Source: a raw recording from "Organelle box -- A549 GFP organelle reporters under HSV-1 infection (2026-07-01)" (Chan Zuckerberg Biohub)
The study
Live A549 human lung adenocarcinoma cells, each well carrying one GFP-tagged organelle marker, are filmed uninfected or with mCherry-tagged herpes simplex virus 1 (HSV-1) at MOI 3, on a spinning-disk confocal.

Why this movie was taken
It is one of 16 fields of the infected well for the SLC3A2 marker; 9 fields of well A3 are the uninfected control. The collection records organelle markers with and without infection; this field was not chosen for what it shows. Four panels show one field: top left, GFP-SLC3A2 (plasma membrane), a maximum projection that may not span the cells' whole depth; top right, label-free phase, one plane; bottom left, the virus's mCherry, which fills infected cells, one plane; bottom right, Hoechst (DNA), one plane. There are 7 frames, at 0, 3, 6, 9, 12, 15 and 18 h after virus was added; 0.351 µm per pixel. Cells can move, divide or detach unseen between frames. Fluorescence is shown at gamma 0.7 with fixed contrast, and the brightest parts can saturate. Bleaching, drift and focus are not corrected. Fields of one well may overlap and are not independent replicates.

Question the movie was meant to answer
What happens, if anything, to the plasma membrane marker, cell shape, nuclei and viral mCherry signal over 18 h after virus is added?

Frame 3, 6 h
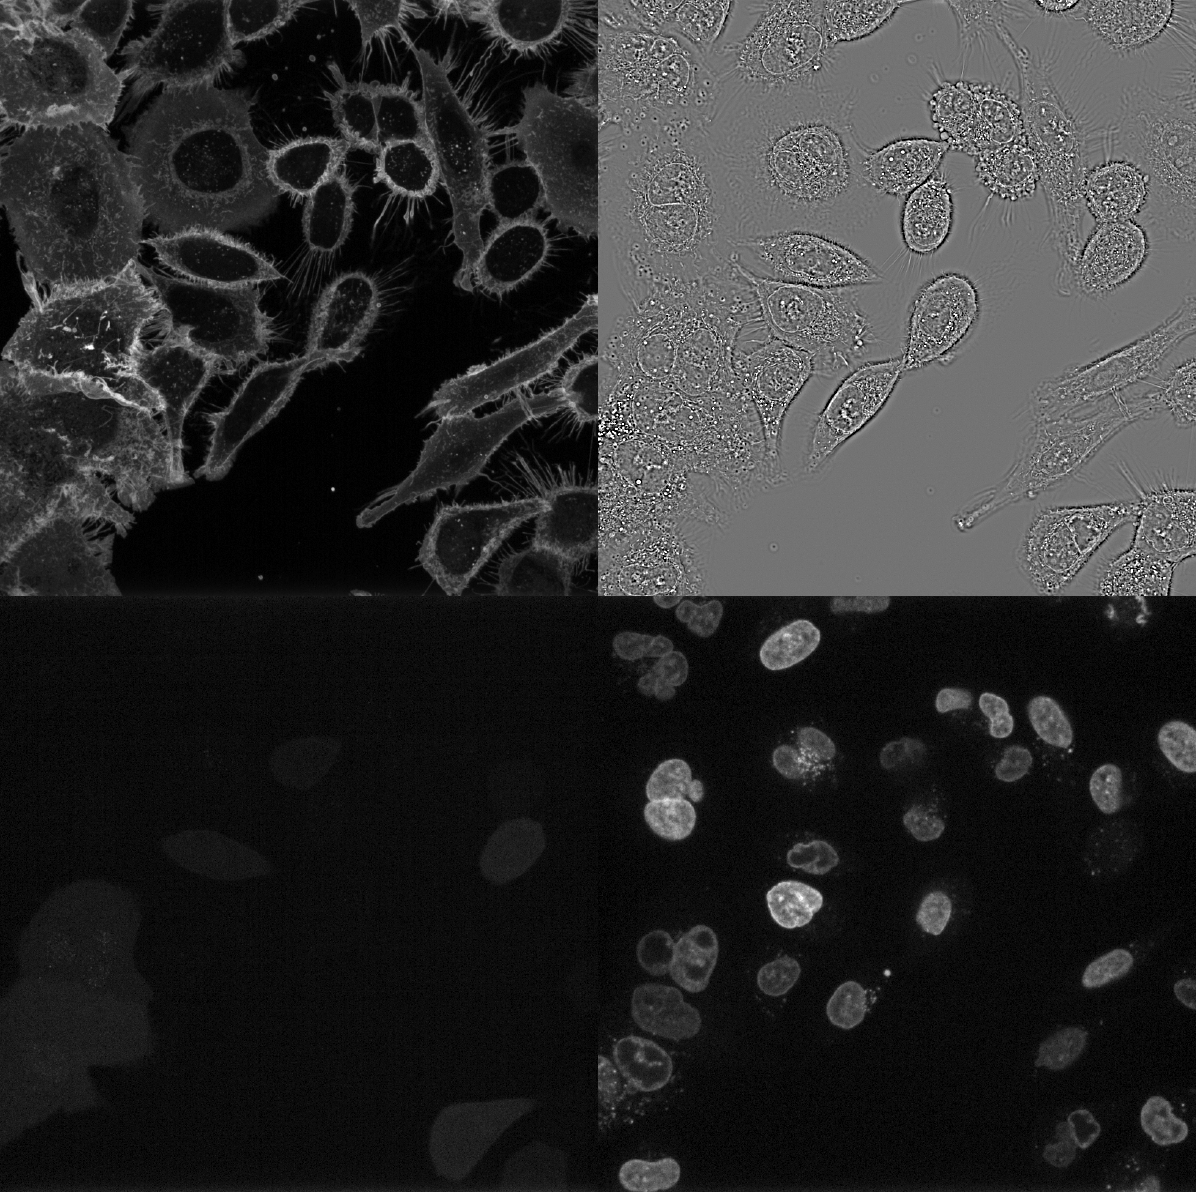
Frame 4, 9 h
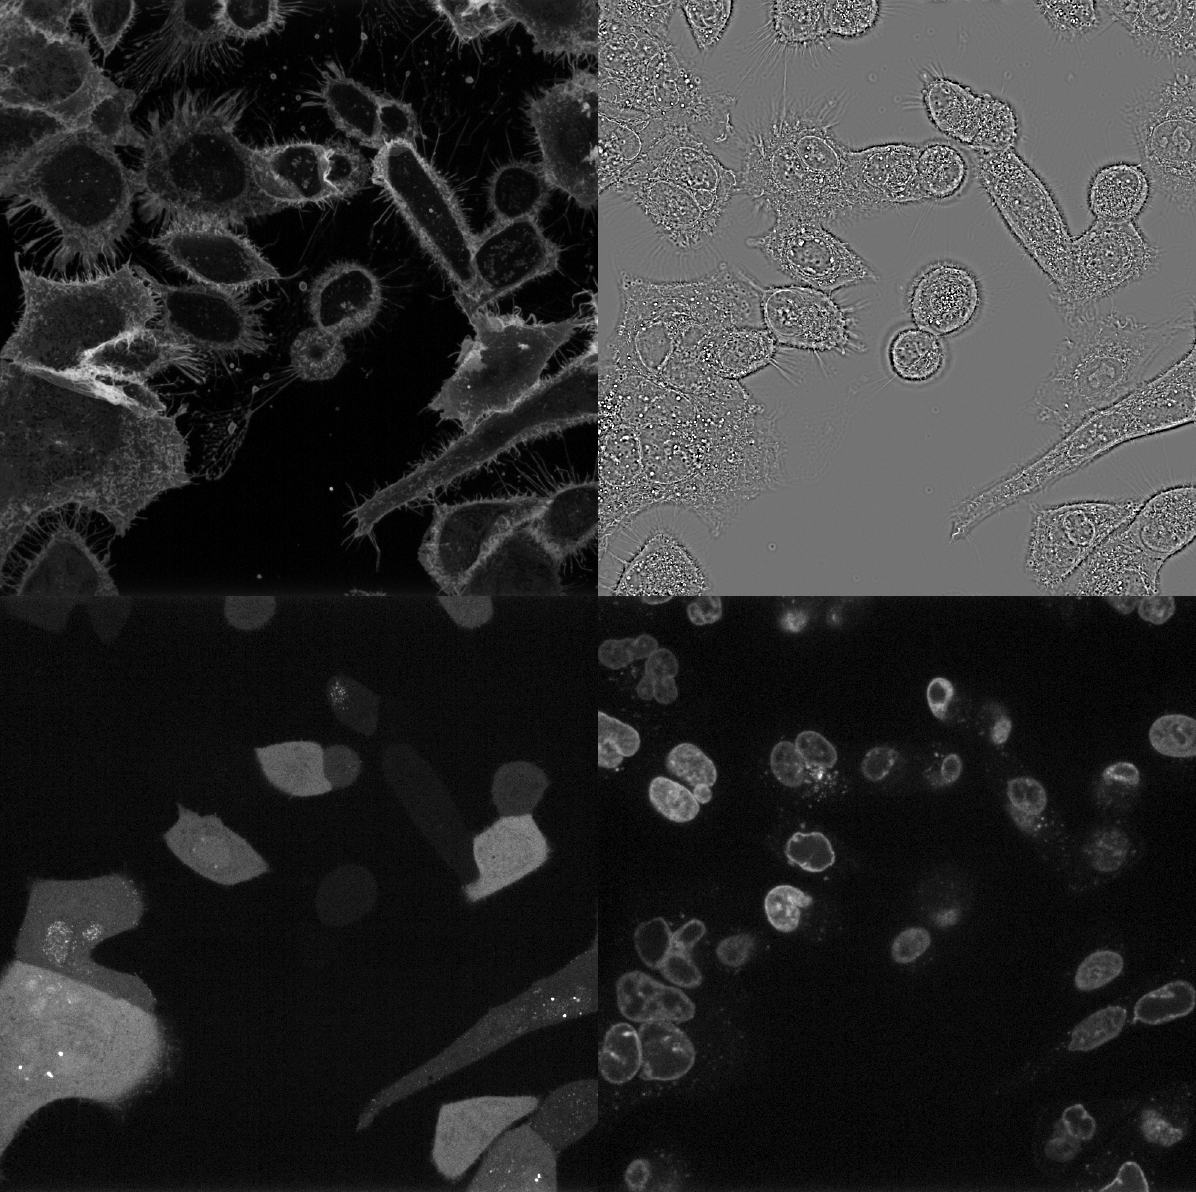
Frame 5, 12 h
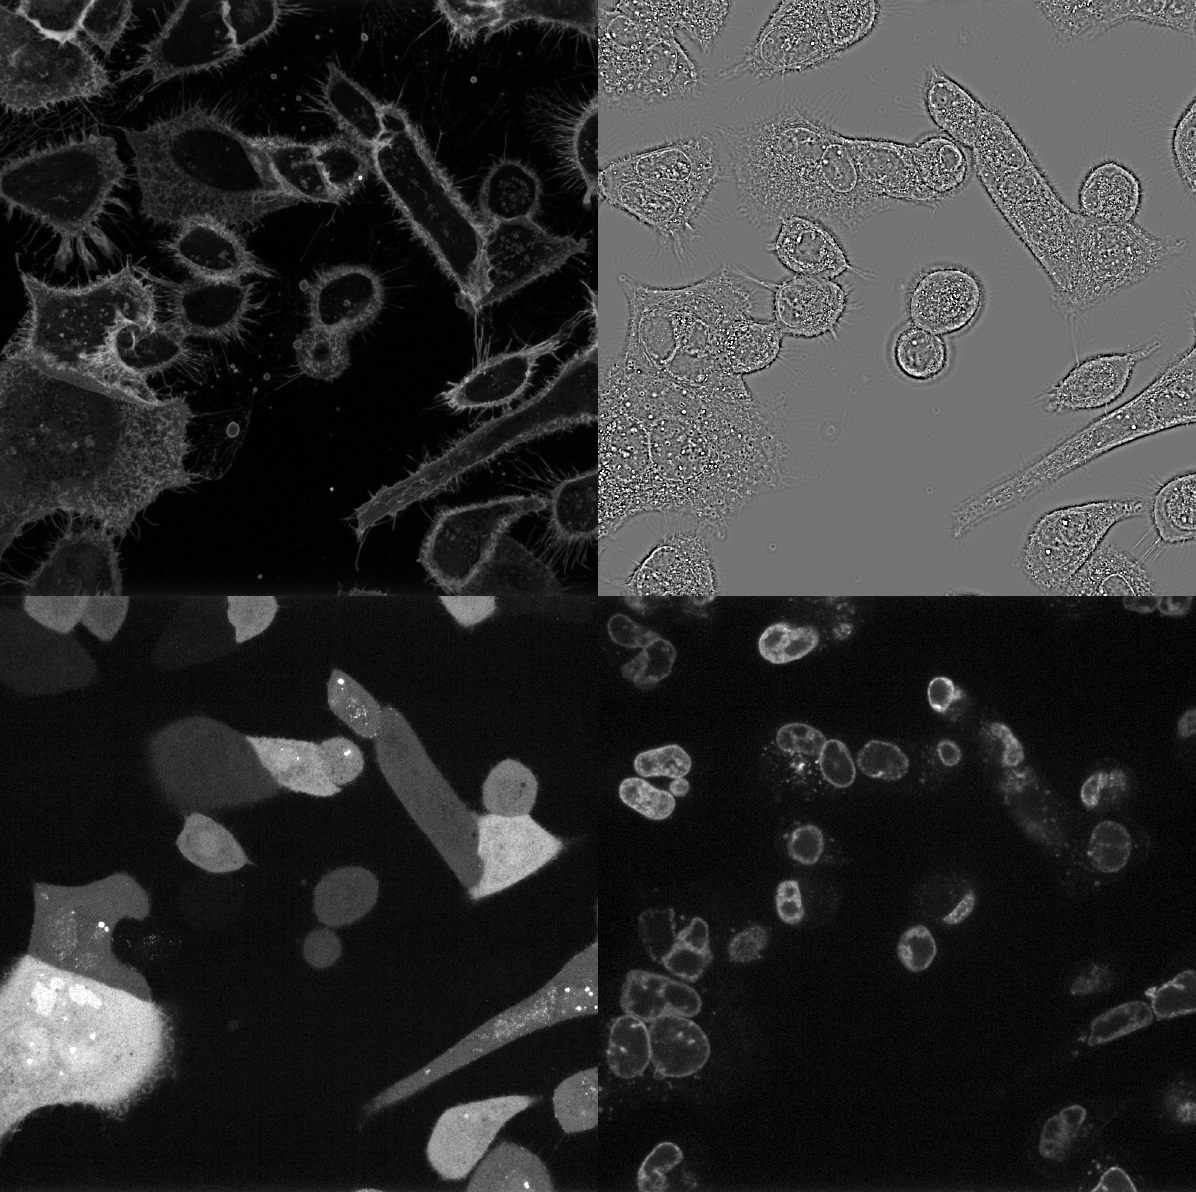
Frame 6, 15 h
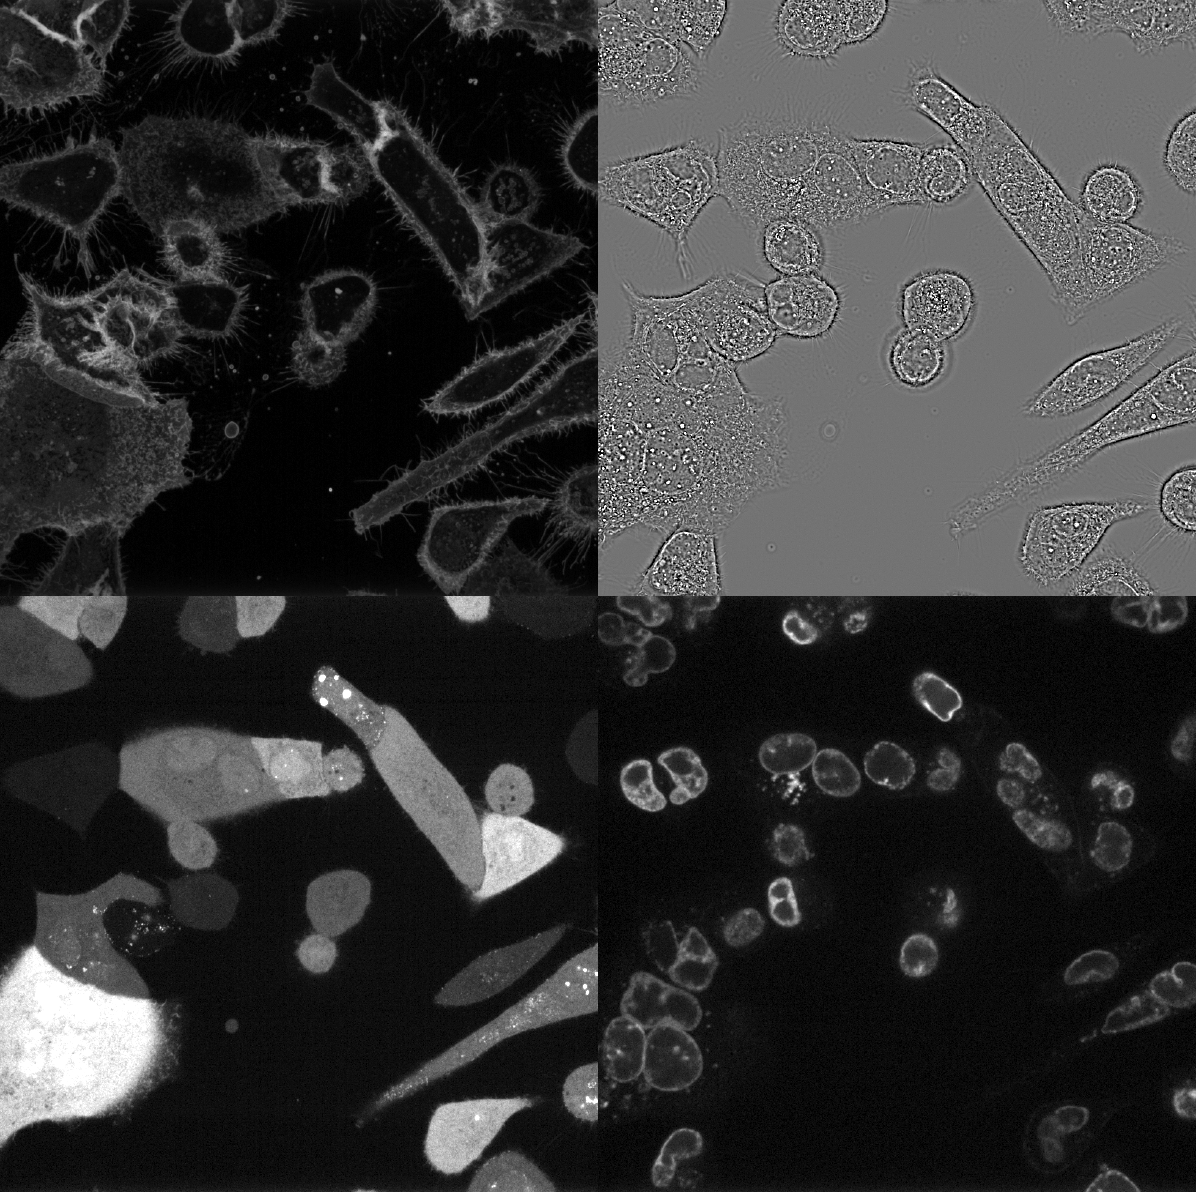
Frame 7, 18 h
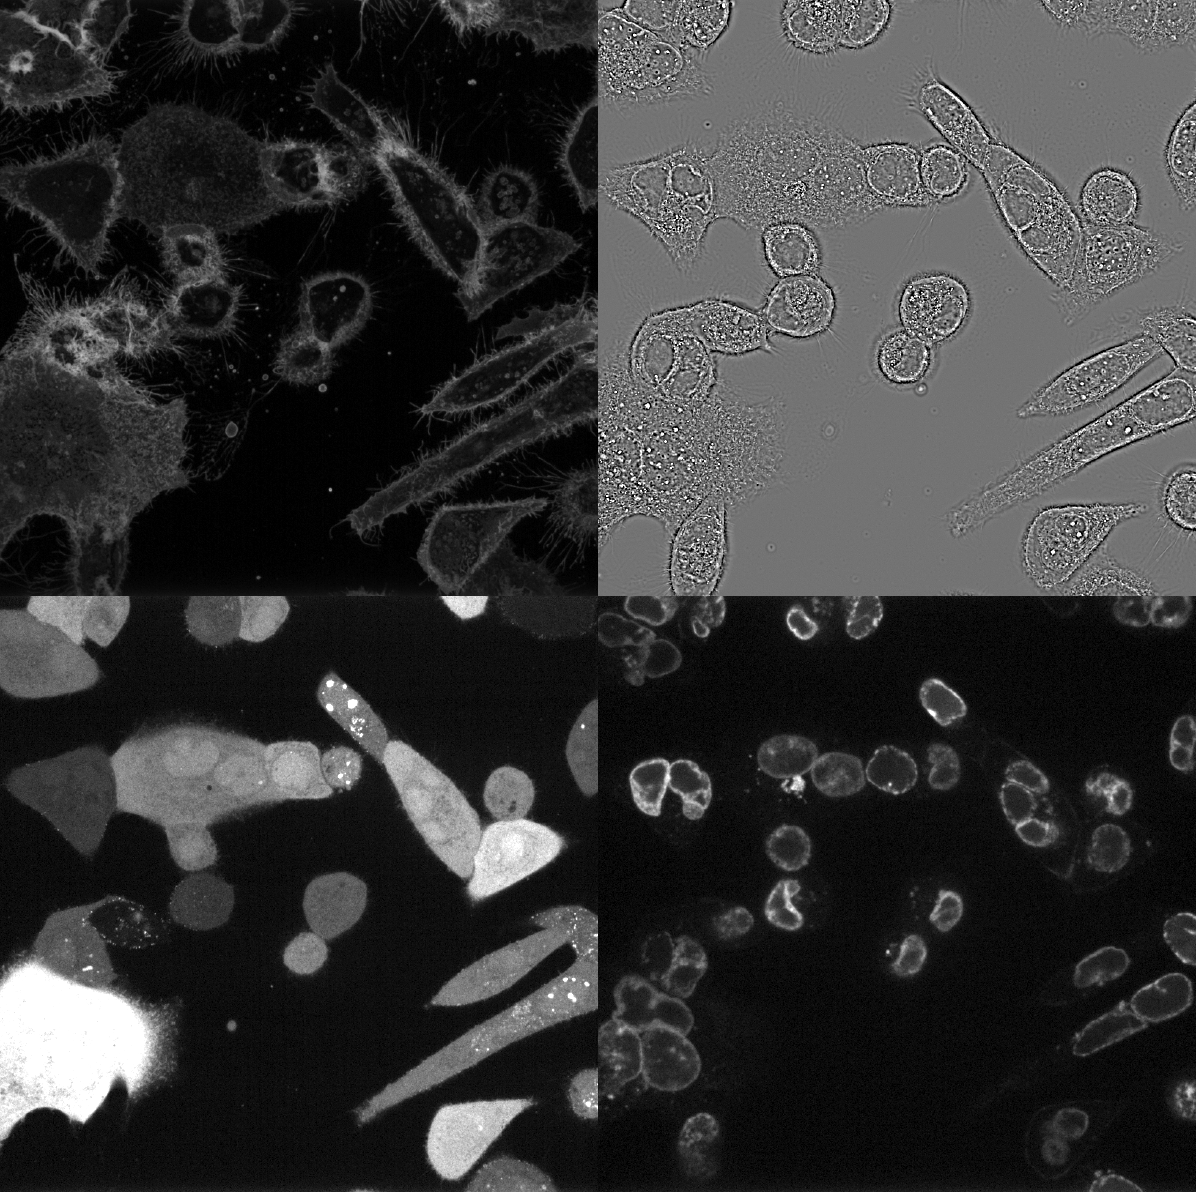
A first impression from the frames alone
A cell carries bright mCherry puncta with almost no diffuse signal for at least 6 h. The puncta strengthen from 12 to 15 h and persist at 18 h, while the diffuse signal stays faint although neighbours fill. Large amounts of punctate protein without a soluble pool suggest uptake of viral particles or debris from bright neighbours, a restricted infection, or quick incorporation of scarce protein into assemblies. The position beside strong producers fits uptake but does not show it.

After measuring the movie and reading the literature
A cell with viral specks but faint glow
One herpes-infected lung cell carries bright specks of viral red protein for at least six hours while the rest of the cell glows only faintly; similar speckled dim cells are a minority in the same well, and about as many of them as of the unspeckled dim cells go on to fill with red.

Tests that would settle the cause (the identity of the mCherry tag, ICP4 and LAMP1 staining, blocked uptake, imaging every few minutes) could not be run. A test I could run, whether speckled dim cells go on to fill more often than unspeckled ones, came out against a puncta-first stage.

What is seen. HSV-1-infected A549 cells in this well switch on mCherry at different times. The flagged cell is separate, with its own nucleus and GFP outline, in a notch of a bright neighbour. It has no puncta at 6 or 9 h, 9 at 12 h and 15-17 at 15-18 h, brighter and partly along the cell edge. The space between them is not empty: 23, 34 and 38 at 12, 15 and 18 h, against 14-19 in cell-free pixels at matched distances from bright cells. That is about a third of the nearby rounded dim cell at 18 h.

How general it is. In four infected fields, 12 of 47 linked nucleus-intervals with diffuse signal of 18-60 had at least four puncta; below 18, 2 of 66 did; controls gave 3 of 372 nucleus-frames. Three hours later 7 of 12 spotted and 23 of 35 unspotted nuclei exceeded 100; one spotted link is wrong, making 6 safer. Puncta therefore neither predict nor prevent filling, and seldom come before any diffuse signal. Of eight hand-picked cases, three passed 60 by 18 h; only one is a clean fill.

What is inferred. I favour a late or slow infection with scarce new mCherry in assemblies or vesicles (about 50%). One field-14 cell keeps puncta and near-background diffuse signal while its chromatin is marginated, so a dark cytoplasm does not mean no infection. Uptake from neighbours remains open (about 30%): in one field-1 cell puncta cluster beside a bright neighbour before diffuse signal rises, but unspotted dim nuclei are about as close to bright cells as spotted ones. This cell may also be restricted: no clear margination, and a plateau. Slow and stopped cannot be separated by 18 h.

Limits. Projection cannot create the puncta because mCherry is one plane, but that plane can miss soluble signal or an overlying process. Peaks clip, and 3 h gaps hide order. All infected fields share one well.

The nearest paper opened, PMC7948757, shows gC-mCherry going from juxtanuclear compartments to the cell edge in asynchronous cells. The record names no tag and mentions no puncta. What remains is a count of dim speckled cells for an unnamed tag: a new case of known behaviour.

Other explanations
1. Uptake of neighbours' progeny particles, light particles or debris, possibly as secondary infection; about 30%. For: late onset; 5 of 8 cases within 10 µm of a bright cell; in field 1 cell E the 15 h puncta cluster at the side touching a bright cell, then mostly disappear as diffuse signal rises. Against: unspotted dim nuclei are about as close (per-field medians 7.6-26 µm; no power); cells B and G are 30 and 48 µm away; infected fields show no excess spots at 3 h (5 per field against 2-7), so single input particles are not visible.
2. Restricted or abortive infection here: about 25%, compatible with either account. For: plateau, no margination. Against: slight rise continues; filming stops at 18 h.
3. Autophagic or lysosomal mCherry: about 10%, overlapping the main account. Target and cell B puncta do not track Hoechst specks (z -0.9 to 1.1); one of eight tests (field 1 cell D) gave z 3.2. No lysosome marker.
4. Overlying process of another cell: about 7%. Puncta follow the target's outline, but there is one mCherry plane.
5. Autofluorescence: about 2%; control specks are far dimmer.

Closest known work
Nearest: PMC7948757 (passages opened): gC-mCherry HSV-1 first appears juxtanuclear, then in spread compartments and at the plasma membrane; cells in one dish differ in stage. Same: asynchronous cells, perinuclear then edge signal. Differs: known membrane glycoprotein, no soluble fill described in what I read.
PMC4664988 (passages opened): review; tagged VP22 shows nuclear and cytosolic puncta by 4 h, tagged VP26 makes nuclear puncta and aggregates, mCherry pKa 4.5 or less. Differs: tags known.
PMC3432071 (passages opened): tagged VP26 aggregates in nuclei depending on tag and cell type. Differs: nuclear capsid-protein aggregates.
PMC12716837 (passages opened): gM-mCherry at juxtanuclear compartments at 16 h. Differs: frozen cells, no time course.
PMC6570482 (passages opened): wide cell-to-cell variation and abortive infections. Differs: no puncta.
PMC9241892 (passages opened): tagged pseudorabies and HSV-1 particles seen as puncta in newly exposed cells. Differs: minutes to hours after inoculum.
PMC5742154 (abstract only): light particles.
Left as new: only a count of dim, speckled cells for an unnamed tag in A549 cells.

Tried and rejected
- Puncta as a general stage before filling, the claim of my first draft: not supported by the count of linked nuclei.
- Glare as the source of the faint diffuse signal: rejected with distance-matched pixels.
- Autofluorescence: rejected.
- Nearness to bright cells as evidence for uptake: no power.
- Lysosomes through Hoechst specks: no enrichment in the target; one of eight tests positive.
- First cluster census: edge effects near bright cells, used only to find candidates. A check positions were set by hand and selected for puncta.
- Field 1 cell C as a clean fill: doubtful, condensed nucleus and blebs.
- 'No diffuse pool' taken literally: rejected.
- Processing: mCherry is a single plane, so projection cannot create its puncta, but a plane can miss soluble signal or a process above or below. Gamma and grey steps make faint values coarse and peaks clip. Three-hour sampling can miss the order of events and mislink cells.

